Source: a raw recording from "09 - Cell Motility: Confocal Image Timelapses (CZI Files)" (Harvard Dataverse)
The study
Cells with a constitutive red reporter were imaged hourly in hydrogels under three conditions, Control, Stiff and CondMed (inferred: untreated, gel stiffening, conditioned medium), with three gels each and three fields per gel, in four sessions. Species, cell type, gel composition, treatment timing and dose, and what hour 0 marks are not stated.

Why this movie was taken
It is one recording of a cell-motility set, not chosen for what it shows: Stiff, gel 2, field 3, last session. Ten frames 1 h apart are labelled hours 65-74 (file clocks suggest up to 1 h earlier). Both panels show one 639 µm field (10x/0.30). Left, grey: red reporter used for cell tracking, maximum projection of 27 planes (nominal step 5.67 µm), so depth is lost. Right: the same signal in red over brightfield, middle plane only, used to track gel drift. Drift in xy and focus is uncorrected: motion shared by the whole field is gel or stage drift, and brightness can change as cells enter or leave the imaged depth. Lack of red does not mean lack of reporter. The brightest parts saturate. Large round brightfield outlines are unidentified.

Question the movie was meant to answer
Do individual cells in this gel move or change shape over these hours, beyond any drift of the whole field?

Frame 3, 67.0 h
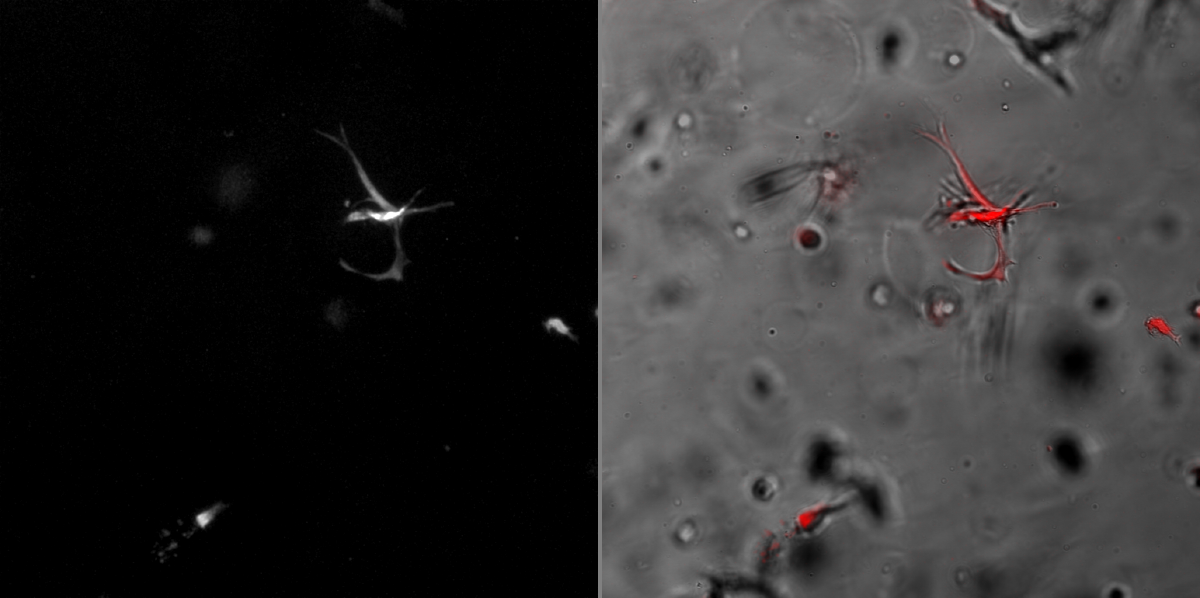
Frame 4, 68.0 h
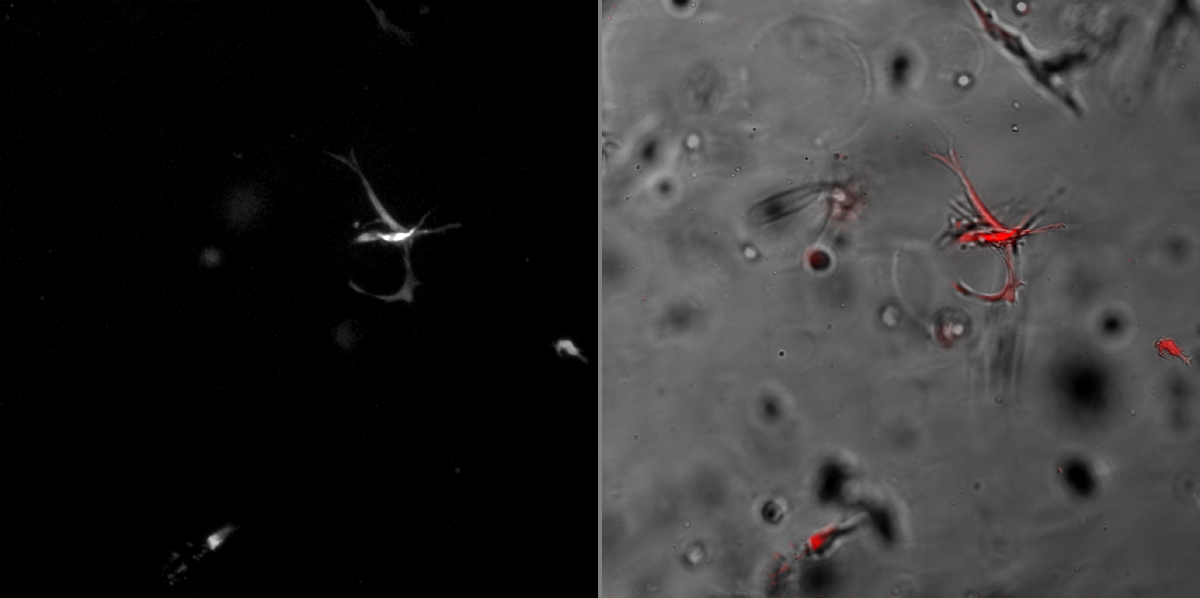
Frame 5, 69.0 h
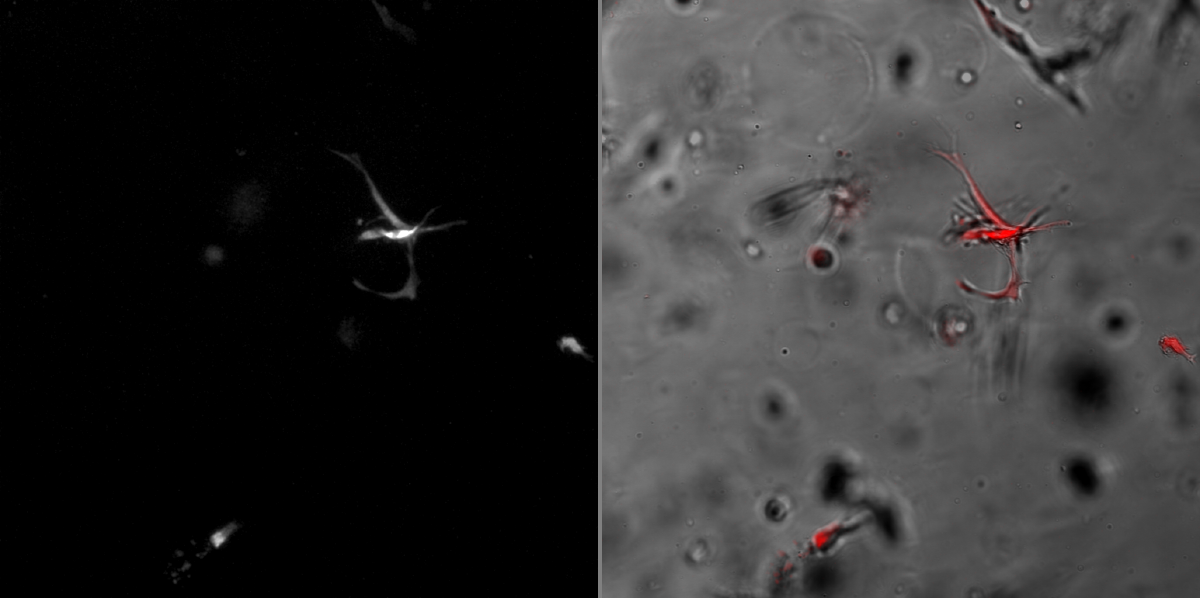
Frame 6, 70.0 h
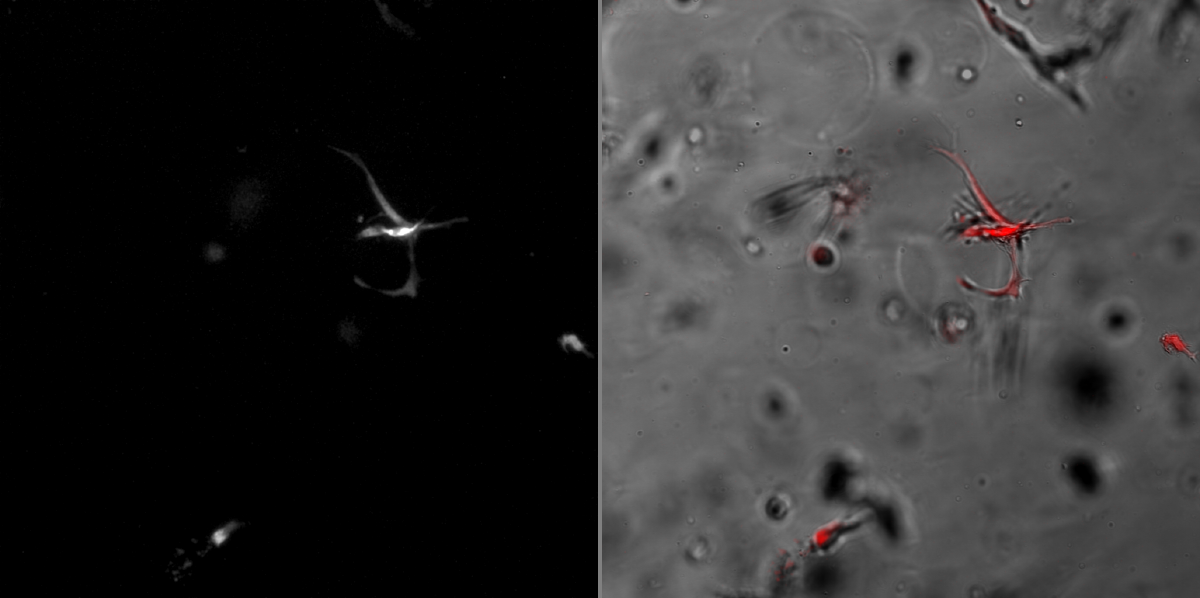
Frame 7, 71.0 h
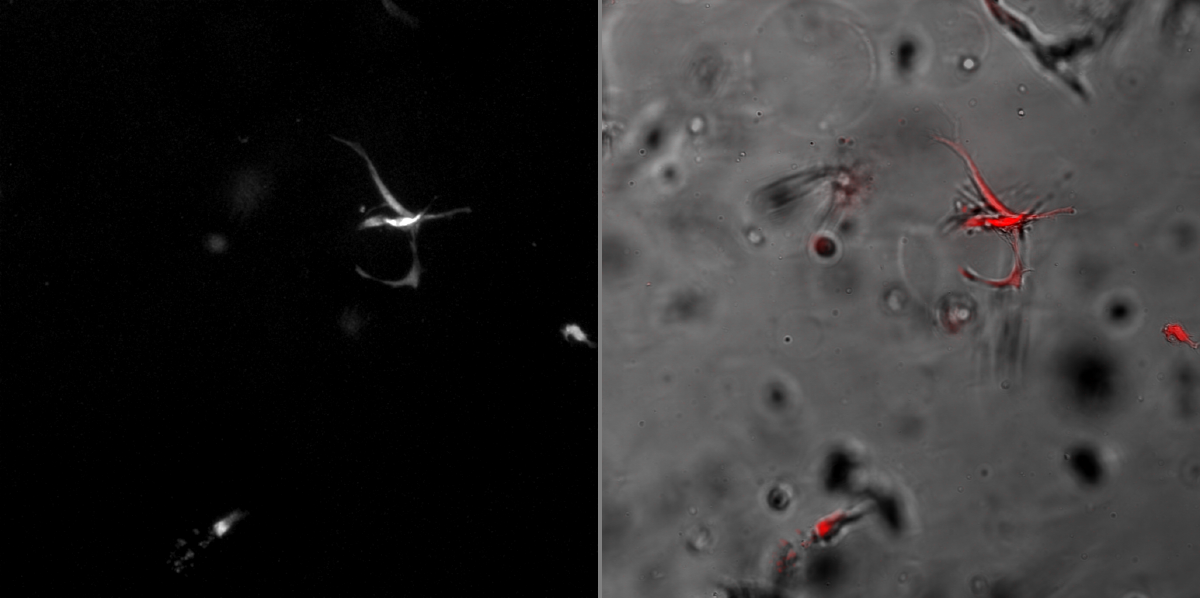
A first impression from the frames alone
A retracted prong leaves a channel-like trace that stays open for at least five hours. Seen: as the upper prong shortens, a pale brightfield strip edged like the prong appears in its former place. It lengthens in step with the withdrawal and is still visible at 74 h, five hours after the retraction was essentially complete. Known: a matrix that was only stretched elastically should tend to close, whereas a matrix cut by proteases or pushed aside irreversibly can stay open. Inference: the cell has left a lasting track even though its body never moved. Probing and withdrawing could therefore build a network of low-resistance paths before any migration. A thin membrane remnant or retraction fibre could also fill the strip.

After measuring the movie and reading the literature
Withdrawn cell arm leaves a lasting trace
In one cell, as an arm slowly pulled back, a faint track stayed in its place for the remaining four to five hours without measurable narrowing, perhaps a tunnel in the gel or perhaps an unlabelled leftover of the cell.

Tests that would decide the cause cannot be run here: there is no fluid dye, membrane dye, matrix label, second brightfield plane or earlier history of this field. The following concerns one prong of one cell.

The cell's upper process is forked. Over the first five hours one prong withdraws while the other stays. After registration to beads in the gel, the red tip retreats about 28 µm at roughly 6 µm per hour and stops at 69-70 h; the brightfield tip retreats with it, within 2 px.

Where the prong had been, a pale strip with dark edges remains to 74 h. Its contrast is 12-15 grey levels against a 99th percentile of 5.5 for random nearby lines, and it ranks 30/30 against matched parallel lines in every frame. Its fringe spacing, about 8 µm, does not narrow; this is not a channel width. Red in the strip equals matched background, though an earlier average hinted at a slight excess. The strip fades by about 20% (p = 0.018), perhaps partly through focus drift. Brightfield is one plane, so projection did not make the strip. The observation is confirmed.

A fainter continuation, with a bend, lies beyond the tip in frame 1 and persists for nine hours. It failed one null but ranked 24/24 against matched lines in all ten frames. Whether an earlier prong made it, or the prong followed a pre-existing feature, was not seen.

The favoured reading is a tunnel or permanently altered sleeve of gel. This is inference. The main rival, a cell remnant, has real support: a Control gel 3 branch leaves a thread and shed fragment without red, and this cell's own right arm loses half its red in the last frame while its outline stays. The main strip differs in being broad, bent and double-edged. Cutting and pushing of the gel cannot be separated, because its chemistry is unstated.

The trace is not shown to be general: of five retractions scored, one left a clear strip, one was ambiguous, one left a thin thread, and two left nothing measurable. Focus and background differ among movies, so these are weak negatives. Conditions cannot be compared.

The idea is already in print. PMC6175826 shows matrix densification that persists after protrusions retract, and lasting channels that survive cell lysis. This case adds an hour-by-hour view of one slow retraction. It does not show that the strip is open, easy to enter or reused.

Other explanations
1. Cell remnant (collapsed membrane sleeve, retraction fibre, deposited matrix): about 24%. For: Control gel 3 leaves a thread and shed fragment without red; Stiff gel 3 has brightfield filaments with only patchy red; in this same cell the outer right arm loses about half its red in frame 10 (34.0 to 15.6) while its beaded brightfield outline stays; slow fading would also fit. Against: the main strip is about as wide as the prong, bent and uniform.
2. Pre-existing groove, interface or fibre that the process had followed: about 13%. For: the distal trace is already there in frame 1. Against: the proximal strip matches the prong's path and width. Earlier history is unavailable.
3. Process still present but too dim or out of the confocal depth: about 4%. Against: the sister process stays red and brightfield contrast falls about threefold as the red tip passes.
4. Optical, drift, projection or display artefact: about 1%. The strip stays with gel fiducials while the field shifts by over 30 px and ranks 30/30 against matched lines. Brightfield is a single plane, not projected.

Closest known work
PMC6175826 (opened by passages), Nat Commun 2018, nearest: cancer cells in high-plasticity nanoporous IPN gels. Same: protrusions extend and retract for hours, matrix densification persists after protrusions retract (Fig. 4g), and cells leave lasting channels 2-3 µm wide and over 50 µm long in some cases; similar channels remain 3 h after lysis (Fig. 4h,i). Their claim that protrusions open channels before migration is the first reader's idea. Differs: labelled matrix, known cells and gel, protease-independent; here an unlabelled, unnamed gel, brightfield only. Left as new: an hour-by-hour view of one slow 28 µm retraction exposing its trace, in a cell that does not migrate away during the movie.
PMC10980809 (opened by passages): microtracks as easier migration routes, in engineered bicontinuous gels; no trace of a retracted prong in the passages read.
PMC9980292 (opened by passages): lung fibroblasts extended their processes over 7 days in synthetic gels with MMP-degradable crosslinks, unlike in non-degradable ones; relevant to proteolysis only if this gel is similar, which is unknown.
PMC11081009 (abstract only): retraction fibres are left from retracted protrusions; supports the remnant rival.

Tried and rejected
Drift or misregistration as the source (local fiducials). Background texture (random-line null; matched parallel-line null). Focus change as the whole cause. Hidden red process. A general repeat across movies (1 of 5 scored retractions). Right arm of the same cell as a second retraction: rejected, its red end stays at x = 464-468 px; the red only dims in frame 10. True channel width: not measurable with 10x/0.30 brightfield. Re-use of a track in Control gel 1: by eye only. A last literature search was refused, so the search is incomplete.

